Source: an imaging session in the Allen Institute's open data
# When the mouse stops working, half its inhibitory cells keep rising in the gaps

This mouse gave up its task after twenty minutes. It then ran for a few minutes and sat through the last half hour, fidgeting now and then, while the pictures kept coming. One patch of visual cortex therefore met the same stimuli in a working, a running and an idle animal.

Most of its inhibitory neurons followed one of two opposite patterns. About a quarter were excited by the pictures, and their responses halved between work and idleness. More than half were most active between pictures, and their response to a missing picture outlasted the animal's interest in the task. When the pictures finally ended, these cells rose and stayed high for minutes. In the idle mouse, both groups also rose together with movements of about a centimetre.

## The circuit and the experiment

Inhibitory neurons in primary visual cortex come in several families. From other work, parvalbumin cells restrain the cell bodies of excitatory neurons, and somatostatin cells restrain their dendrites. VIP cells mainly inhibit somatostatin cells, which inhibit them in return. Layer 1 holds further types, such as neurogliaform cells, that act on the topmost dendrites. Here all families carried the same calcium indicator, jGCaMP8s, so they can be compared side by side but not identified.

The animal was a five-month-old male. Eight planes, 26 to 284 µm deep, were imaged about 9.5 times a second. They yielded 324 usable cells, after leaving out a third of the cell bodies because the tissue drifted sideways and corrupted the edges of the view. Activity is given as ΔF/F, the percentage change in a cell's fluorescence.

For an hour, one of eight natural images from the training set appeared for 250 ms, followed by 500 ms of grey. The image repeated until it changed, and licking after a change earned water. On 193 occasions an image was omitted. Five minutes of grey screen came before and after the task.

The mouse reported 35 of 52 changes in the first 15 minutes and none of the 232 after minute 20. It ran for most of minutes 24 to 29. Below, "working" means the first 15 minutes and "idle" means minutes 32 to 60.

## Most superficial cells prefer the gap

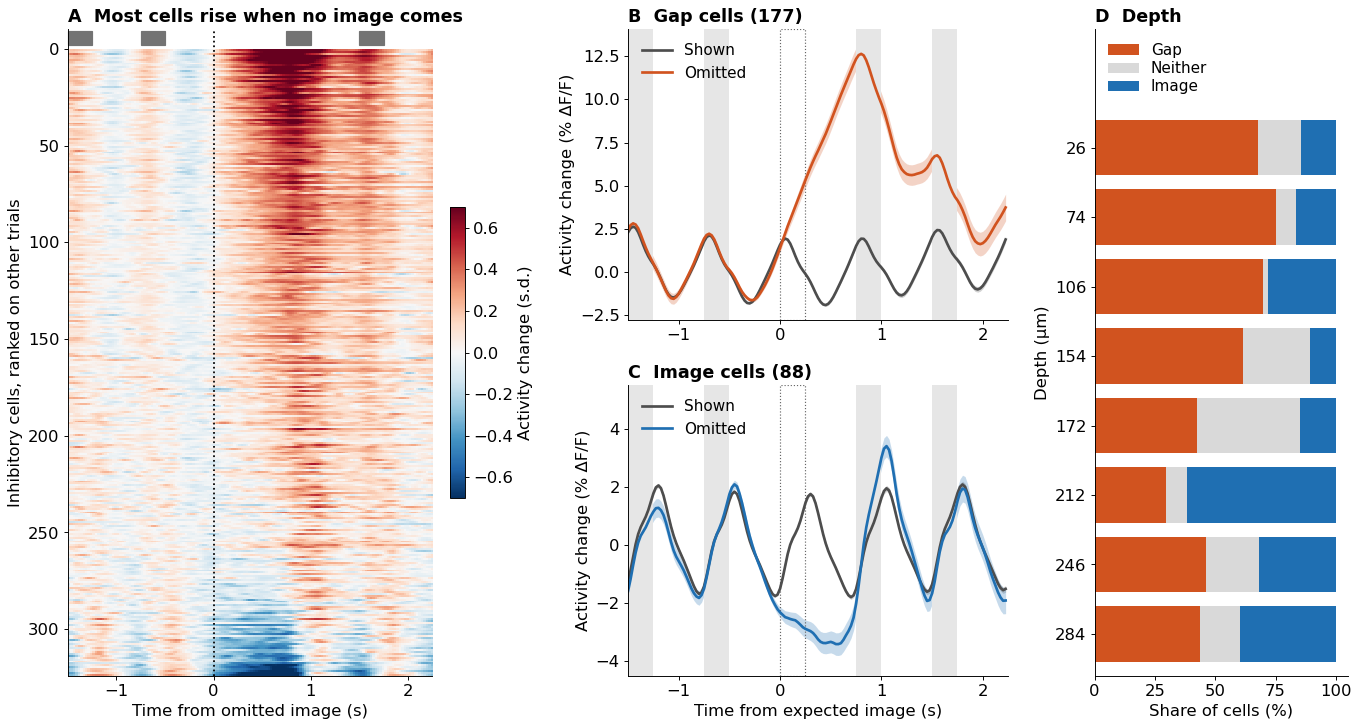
Of the 324 cells, 177 (55%) climbed during each grey interval and climbed further when an image was omitted. I call them gap cells. Their activity turned upward about 200 ms after an image vanished, and turned down about 60 ms after the next appeared. Another 88 cells (27%), the image cells, rose with each image and peaked about 310 ms after its onset. The remaining 59 met neither description, and the groups are ends of a continuum. In the figure, grey bars mark images and the dotted marks show the omitted one.

The balance shifted with depth. Down to 172 µm, 63% of cells were gap cells and 17% were image cells. From 212 µm downward the two were about equal, at 41% and 43%. Glow from surrounding axons and dendrites did not create the division: subtracting all of it still left 157 gap cells and 90 image cells.

VIP cells are known to be suppressed by familiar images and to ramp between them (Garrett et al., 2020, eLife), so many gap cells are probably VIP cells. The image cells probably include parvalbumin and somatostatin cells, whose firing could be what cuts each ramp short. What stands out is how common the ramp was. It appeared in 46 of the 64 cells in the top two planes, at layer 1 depths, where VIP cells are usually a minority. My guess is that other layer 1 types share it, although active cells are easier to detect and may be over-represented.

## An omission lets the ordinary ramp continue

Omissions raised the activity of 222 cells and lowered that of 33. Gap cells rose by about 14% from trough to peak, against 4% in an ordinary cycle. The response was as large in the 76 omissions during which the wheel stayed still.

A cell that detects a broken expectation should change course when the image fails to arrive. Gap cells held their course. They were climbing at 15.0% per second just before the expected image and at 14.5% per second just after, and no single cell steepened significantly. With the wheel still there was a hint of steepening, from 12 to 15% per second, too slight to be sure of.

The ordinary ramp also predicted the omission response. Cells that ramped more in normal gaps rose more in omissions, with a correlation of about 0.8 across separate sets of trials. The preceding picture mattered too. The rise ranged from 7% to about 15% across the eight images, and was larger after those that left steeper ordinary ramps.

The probable mechanism is recovery: each image suppresses the gap cells, and an omission gives them longer to recover. Spike recordings in this task likewise show ramps passing unbroken through omissions (Nitzan and Buzsáki, 2025, Science Advances), and similar ramps occur in untrained mice (Huang et al., 2026, Science Advances). A fixed rhythm cannot exclude anticipation that starts early in every gap, but nothing here requires it.

## Image cells weaken as the mouse withdraws, and gap cells carry on

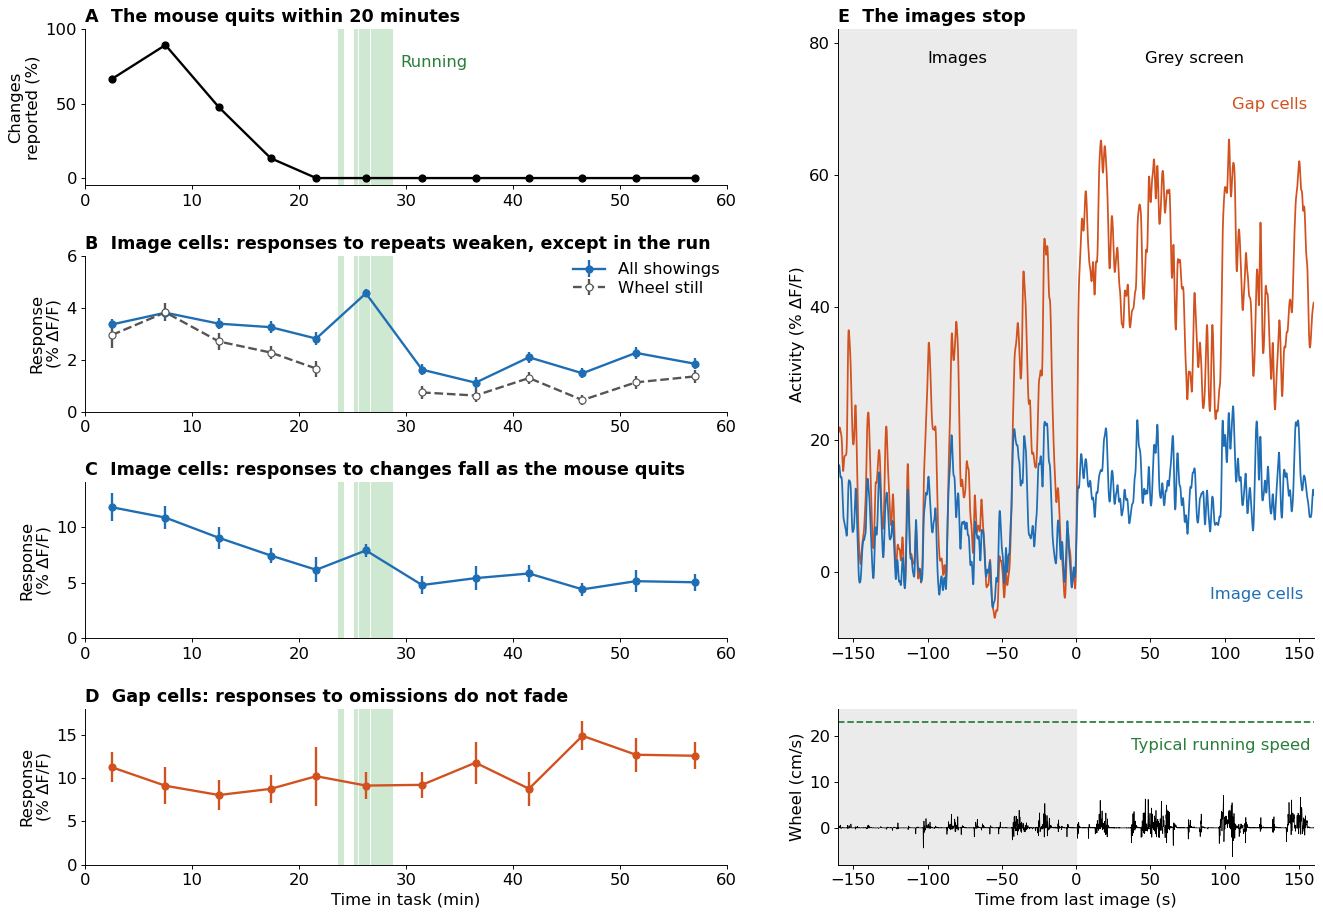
Image cells answered a repeated picture with a rise of 3.5% while the mouse worked, nearly 5% while it ran and 1.6% when it was idle. The decline was nearly unanimous, appearing in 85 of the 88 cells. Their response to a change of picture also halved, from 10.2% to 5.0%.

The decline began as the mouse lost interest. In the minutes between the last reward and the run, the response to a change was already down to about 6%. The response to repeats was still 2.9%, but the mouse was restless and movement propped it up. With the wheel still, it had fallen from 3.1% during work to 1.7%.

Strong responses did not require the task, however. The largest responses to repeated pictures came during the run, when the mouse was ignoring the changes. In the idle period they continued to follow the animal's state, reaching 2.5% around small movements and 0.9% during stillness.

Gap cells showed no such loss. Their omission response, measured from the level just beforehand, was 10.2% in the working mouse (95% interval 8.0 to 12.3) and 12.3% in the idle mouse (10.7 to 14.0). Their ordinary ramp was also unchanged on average. The ramp therefore needs neither licking nor a recent reward.

Arousal probably sets the strength of the visual drive to image cells, in keeping with the known enhancement of inhibitory activity by locomotion (Pakan et al., 2016, eLife). The pupil was not available to confirm this, and because the mouse worked and quit only once, slow habituation may contribute. Fading of the signal is an unlikely explanation, because the image cells lost only about a tenth of their brightness and the focus drifted by about 5 µm at most.

The result also complicates the simplest circuit. If the image cells as a group supplied the suppression, halving their response should have flattened the gap cells' cycle. Perhaps a small subset does that job, or a weakened input is still sufficient.

## When the images end, gap cells stay high for minutes

The end of the task was in effect an omission that never finished (panel E above). Gap cells climbed within about two seconds and remained elevated for the 160 seconds before the mouse next ran. Counting only moments when the wheel was still, their mean activity went from 10% in the preceding 160 seconds to 41%, and 174 of the 177 cells rose. For comparison, running during the images had held them at 52%. Image cells rose much less, from 4% to 12%.

Gap cells with larger omission responses made larger steps (rank correlation about 0.6, or 0.5 after allowing for their sensitivity to running). No measurable echo of the image rhythm remained. Late in the session, the stream of pictures seems to have been holding these cells far below the level they would otherwise reach. VIP cells are known to be suppressed by high-contrast stimuli (Millman et al., 2020, eLife), which would fit.

Simple release from suppression may not be the whole account. Gap cells did not drop when the pictures first began, although the mouse started working at that same moment. They also seemed more active on the final grey screen than on the opening one, but most of that difference disappears when both are measured against one fixed baseline. An hour of stimulation may have built up a rebound, or the sudden blank may have roused the mouse, which fidgeted about a second after the last image and moved more thereafter. This happened once, so both ideas are guesses.

## A fidget recruits nearly every cell

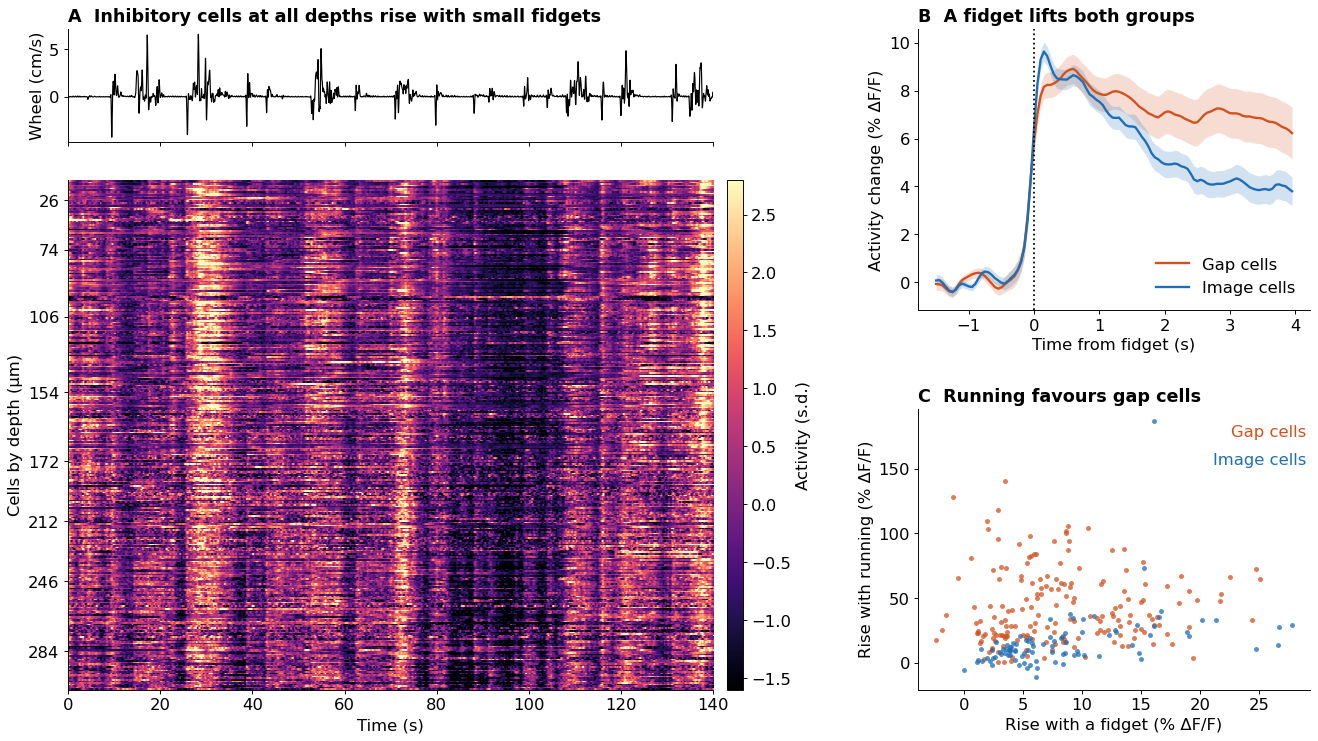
The idle mouse broke at least three seconds of stillness 152 times, typically every nine or ten seconds. These fidgets were stereotyped and tiny. In 89% the wheel first rocked backward, and it typically travelled 0.9 cm in the first second.

Fidgets raised the activity of 303 of the 324 cells and lowered that of one. Gap cells and image cells, which move in opposition during the pictures, rose together by 8.2% and 8.5%. For image cells this exceeded the response to a change of picture in the same period. On held-out stretches of the idle period, wheel movement accounted for 36% of the variance in average activity, while images, changes and omissions together accounted for 12%.

Movement of the brain is an unlikely cause, since it should brighten some cells and dim others. With the surrounding glow fully subtracted, 261 cells still rose and only seven fell. A shift of the picture on the retina is also insufficient, because image cells rose promptly even for fidgets that began during the grey interval. The rise was already about half complete when the wheel began to turn. That would fit a central command or a burst of arousal, although the lead was only about a tenth of a second and the body may stir before the wheel does.

Running recruited the cells in different proportions. It lifted almost all of them, but gap cells by 46% and image cells by only 16%. A cell's fidget response predicted its running response only weakly, with a rank correlation of 0.30.

My guess is that two influences are at work. A brief surge of excitation would reach nearly all the cells as a movement starts. A slower neuromodulatory drive would build during running and favour gap cells. Slower calcium signals in gap cells could exaggerate this difference. Fidget responses were also weaker on the prolonged grey screens, so they depend on context.

## The network fluctuates as one, with a second division by depth

In the idle mouse, cells shared much of their variation in activity from one showing of a picture to the next. The average pair had a correlation of 0.37, against zero when the traces were shifted in time, and 97% of pairs were positively correlated. One common rise and fall carried 41% of this variation. These were swings in overall level lasting a few seconds; the brief rises evoked by each picture correlated at only 0.05.

Distance hardly mattered. Cells in different planes correlated at 0.38 when less than 50 µm apart sideways, and at 0.34 when more than 300 µm apart. The average fell to 0.24 when the wheel was still, to 0.26 with all surrounding glow removed and to 0.17 with both, so fidgets and contamination together explain about half of it.

During sustained running the average correlation dropped to 0.10, compared with 0.32 to 0.45 in idle stretches of equal length. A likely reason is that the cells share a state signal which wanders at rest and stays high during a run. Saturation of the indicator could contribute.

A second pattern, carrying 6% of the variation, set deeper, change-sensitive cells against superficial ones. It cut across the gap cells. Of the deep gap cells, 74% responded extra strongly to changes, against 43% of the superficial ones, and their fidget responses were nearly twice as large. A shared ramp thus probably conceals more than one cell type. Other work finds that molecular subtypes of interneuron do differ in how they follow brain state (Bugeon et al., 2022, Nature).

## One showing is enough to adapt the image cells

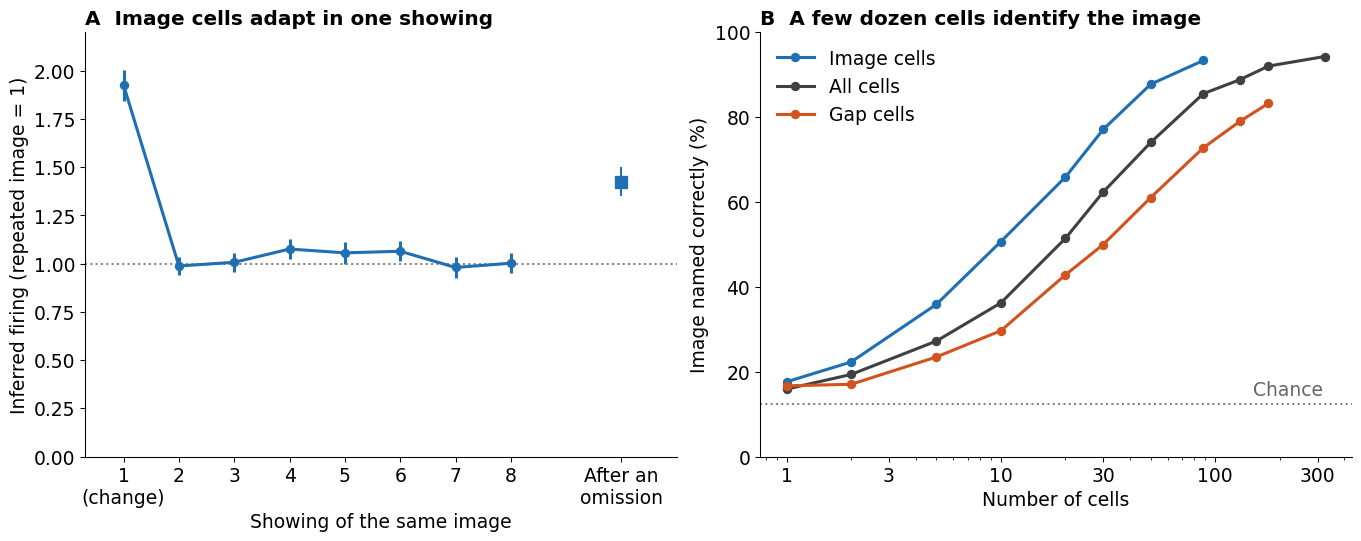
A changed picture evoked more activity than a repeated one in 193 cells, including 72 of the 88 image cells, and less in none. About 110 cells did so after minute 20, when changes no longer brought licks or water. The image cells' firing, inferred from their calcium signals, was 1.9 times its usual level on the first showing. On the second showing it was already back at the usual level, and further repeats did not reduce it.

A pause restored part of the response in some cells. After an omission, which lengthened the grey interval from 0.5 to 1.25 seconds, image cells fired at 1.4 times the usual level to the same old picture. About a third of them had quietened during the pause and then answered more strongly, at 1.3 times the usual level. The rest, as a group, had begun to climb before the picture returned, rather like gap cells, so their extra firing need not be a stronger response. Both the response to changes and the recovery in that third persisted when the wheel was still.

The likely mechanism is adaptation in the excitatory inputs that carry each picture, setting in after one exposure and recovering over a second or more. A new picture would reach the image cells through fresh inputs, so no explicit comparison with the old one is needed. Extra disinhibition from the gap cells could add to the response after an omission.

## Ten cells reveal a fidget, and a few dozen reveal the picture

Despite their shared fluctuations, the cells distinguished the eight pictures. On held-out trials, a linear readout named the picture 51% of the time from 20 random cells, 74% from 50 and 94% from all 324, where chance is 12.5%. Twenty image cells reached 66%. Twenty gap cells reached 43%, so their activity also depends on which picture is being shown. Movement took fewer cells: ten told a fidget from stillness 86% of the time, where chance is 50%.

The surrounding tissue alone identified the picture 81% of the time, but subtracting its signal left the cells' accuracy at 94%. Each cell probably inherits a modest preference from the excitatory neurons it samples, and these preferences add up. Errors clustered at changes, where the calcium pattern pointed to the previous picture more often than to the new one (59% against 39%). This reflects lingering calcium rather than memory, because the cells' inferred firing named the new picture on 88% of changes and the old one on 3%.

The information survived the mouse's withdrawal. Well-repeated pictures were identified over 99% of the time from the whole population in both the working and the idle animal, although accuracy from 20 cells slipped from 62% to 54%. A change could be ranked above a repeat with probability 0.93 in the working mouse and 0.86 in the idle one. In the first 20 minutes, image cells responded somewhat more to reported than to missed changes, but the misses came later, and the difference was within chance once time was allowed for.

The cortex was thus still signalling changes, though more weakly, long after the mouse stopped reporting them. My guess is that the mouse lost its motivation rather than its view of the changes. In this one animal, what the inhibitory cells registered was chiefly whether a picture was present, whether it differed from the last, and how active the mouse was.

